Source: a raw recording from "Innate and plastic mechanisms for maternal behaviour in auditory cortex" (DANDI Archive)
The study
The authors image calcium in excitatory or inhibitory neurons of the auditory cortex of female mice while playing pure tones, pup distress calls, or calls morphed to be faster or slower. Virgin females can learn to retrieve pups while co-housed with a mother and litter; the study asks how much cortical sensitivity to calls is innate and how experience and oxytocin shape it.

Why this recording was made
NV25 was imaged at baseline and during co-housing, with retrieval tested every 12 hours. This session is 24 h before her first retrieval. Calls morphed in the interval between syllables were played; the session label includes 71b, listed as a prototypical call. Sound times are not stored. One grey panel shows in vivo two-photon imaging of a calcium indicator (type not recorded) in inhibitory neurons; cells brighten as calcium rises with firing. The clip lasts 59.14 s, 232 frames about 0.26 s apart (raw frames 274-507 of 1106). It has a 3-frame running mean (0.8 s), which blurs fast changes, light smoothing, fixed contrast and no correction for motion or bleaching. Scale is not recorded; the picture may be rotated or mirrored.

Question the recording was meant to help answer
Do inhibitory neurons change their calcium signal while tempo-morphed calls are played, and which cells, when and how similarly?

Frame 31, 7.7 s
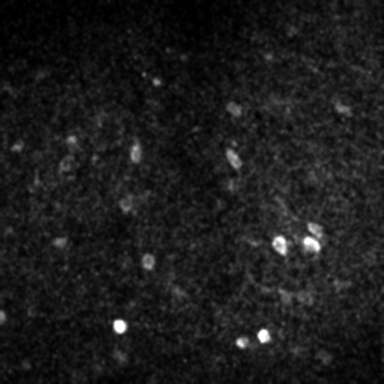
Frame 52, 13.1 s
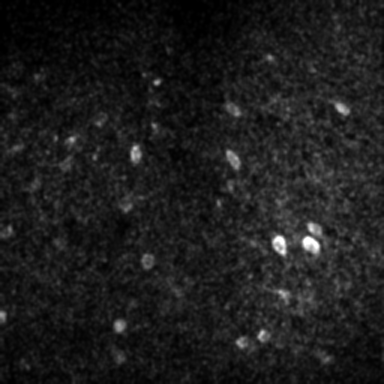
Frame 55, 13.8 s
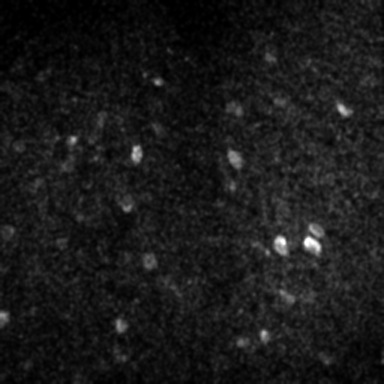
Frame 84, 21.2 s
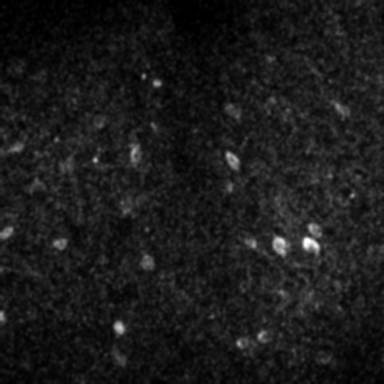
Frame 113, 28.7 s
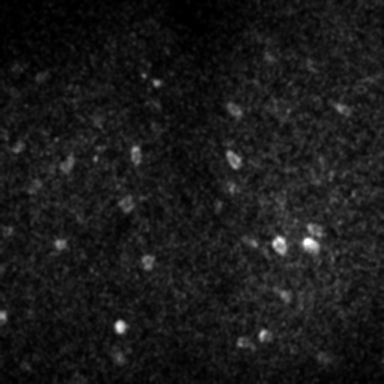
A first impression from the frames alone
One interneuron peaks at nearly regular intervals of about 8 to 9 s. The peaks noted for this cell fall at about 7.7, 15.9, 24.6, 33.5 and 42.8 s, so the gaps are about 8.2, 8.7, 8.9 and 9.3 s. The notes treat them as separate bursts. Near-regular spacing could reflect a repeating sound-trial schedule, which would make this the clip's best hidden candidate for a sound response. It could also be an intrinsic infra-slow rhythm or arousal rhythm; vasomotion and slow cortical fluctuations near 0.1 Hz are known from other work. A peak expected near 51 to 52 s falls within a depth shift, and the cell peaks near 55 s instead. A smaller rise near 37 to 38 s does not fit. Five peaks picked by eye can look regular by chance, and the 7.7 s peak reaches the display limit.

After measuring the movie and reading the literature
One neuron's "9-second rhythm" is not established
One inhibitory neuron in a mouse's auditory cortex lit up five times at roughly nine-second gaps, but other bursts in the same minute break the pattern and the same cell was irregular in two other recordings, so a lasting rhythm is not supported, although a brief one cannot be ruled out.

An inhibitory neuron low in this auditory cortex field brightened several times during a session in which tempo-morphed pup calls were played. The first reader noted five peaks about 8 to 9 s apart and wondered about a sound schedule or a slow rhythm. Sound times, pupil, running and the other 850 or so raw frames are not available, so the cause cannot be tested here.

All five peaks are real, at 7.7, 15.6, 24.8, 33.5 and 43.0 s, and close-ups show the same cell brightening.

The rhythm is weaker than the peaks. The five are 5 of 9 detected peaks, or 5 of 7 with a stricter threshold; at the strictest threshold that keeps them they are 5 of 6, followed by a 12 s gap. The autocorrelation near 9 s is -0.16, where jittered rhythms of the same amplitudes gave 0.25 to 0.73 and rhythms planted in real neighbouring traces 0.10 to 0.78. That was one of the reader's own refuting outcomes, though here only for 59 s. Event times are not locked to any period between 7 and 11 s.

Some measurements lean the other way. The evenness of the run has p 0.007 to 0.021 in surrogates allowed every threshold, and no other ROI of 22 is as even. A comb near 9 s has p about 0.05, though it scores 0.23 where true rhythms score 0.77 and is unremarkable over all periods. Power at 8.5 to 9.9 s has p 0.016 to 0.06, with the period shifting from 7.9 to 10.1 s between halves. None of these corrects for choosing this cell among 23 because it looked regular; my rough correction for evenness gives 0.14 to 0.39.

The same cell lies in two other NV25 clips and is irregular in both, with gaps of 4 to 23 s. None of six clips shows the interval in its mean cell autocorrelation. In the main clip 0 of 22 other ROIs rise significantly with the five peaks, so a regular response shared by the field is unlikely; sparse responses by this cell are not excluded.

Focus changes near 0-6 and 50-56 s may hide or create a beat, but regression did not uncover a rhythm. The running mean cannot make a 9 s period; the short excerpt does make chance regularity easy.

Ongoing interneuron activity (PMC6557841) and arousal-linked input at 0.03 to 0.4 Hz (PMC5105162) are known and would suffice, but linking them to this cell is inference. The source paper could not be opened; the record mentions no rhythm. My reading is irregular events with a chance run of similar gaps, and nothing new is established.

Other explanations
1) Playback schedule near 8-9 s (about 5%). For: calls were played; evenness of one run. Against: 0 of 22 other ROIs rise at p<0.05 at the five times (lowest p 0.06); population-mean ACF -0.23; 2 of 2 other clips of the cell lack the interval while calls were played, though their schedule may differ. A sparse response by this cell to some calls is not excluded, as sound times are absent.
2) Brief intrinsic or arousal rhythm near 0.1 Hz (about 10%). For: evenness, comb and band power as above; whole-clip r 0.54 and 0.49 with two bright cells (0.27-0.32 for 14.8-47 s), so shared state is plausible for the large events. Against: differs between halves, absent in the cell's other clips, neuropil ACF -0.06, and those bright cells do not rise at the five times (p 0.34, 0.68).
3) Motion or focus (about 3% as cause of the five peaks). Shifts up to 3.7 px early; motion, drift, neuropil and two depth-sensitive cells explain R2 0.30, and the residual ACF is -0.03. Focus does affect about 0-6 and 50-56 s, so a beat near 51-52 s cannot be judged fairly: a small 51.7 s bump (F 467) appears while a depth-sensitive neighbour is dim and briefly recovers.
4) Processing. Single plane, no projection. The 3-frame (0.8 s) mean cannot create a 9 s period, but inflates AR1 spectral significance. Display clipping flattens peak heights, not their times. The 59 s excerpt holds only 6-7 cycles, which makes chance regularity easy and is a real limit on both readings.

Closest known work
Nearest opened: PMC6557841 (passages): spontaneous two-photon calcium activity of PV, VIP and SST cells in awake mouse visual cortex; PV and VIP highly synchronised, 42% of SST cells active but uncorrelated with SST neighbours. Same: ongoing interneuron events, some weakly coupled. Differs: visual cortex, known subtype, no call playback; no period in the passages read. What is left as new here: nothing established.
PMC5105162 (opened, passages): noradrenergic axon activity coherent with pupil at 0.03-0.4 Hz. Same: time scale. Differs: axons, pupil measured.
PMC4460767 (opened, passages): spontaneous firing in auditory cortex, VIP 0.85 Hz, PV 4.2 Hz. Differs: anaesthetised, spikes.
PMC8387235 (opened, passages): photometry responses to pup calls in left auditory cortex during co-housing. Differs: bulk signal.
PMC10070758 (not opened, abstract): locus coeruleus and about 0.4 Hz rhythms in awake rats.

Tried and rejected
Tried to rescue the rhythm: log intensity, 0-47 s only, clipped amplitudes, regression on motion and depth-sensitive cells, 15 and 20 s high-pass, phase locking, spectra against three nulls, clip halves, comb score, evenness over all thresholds. Evenness and spectral power stayed borderline. The AR1 scan (p 0.003) ignores the 3-frame smoothing; stricter nulls gave 0.016-0.029, and against smoothed AR the largest excess was at 4.2-4.6 s, not 9 s. An early figure for five CONSECUTIVE even peaks among 7 random ones (p 0.0015) has no minimum spacing, fixes the count and does not describe the 7-peak set, where 37.9 s intervenes; a check replaces it. 12 of 150 bright sites in six clips passed p<0.05 in the band against 7.5 expected, most (4 of 25) in NV47 clip 15981059; not pursued, as the null is lenient and no mean-ACF peak appeared.

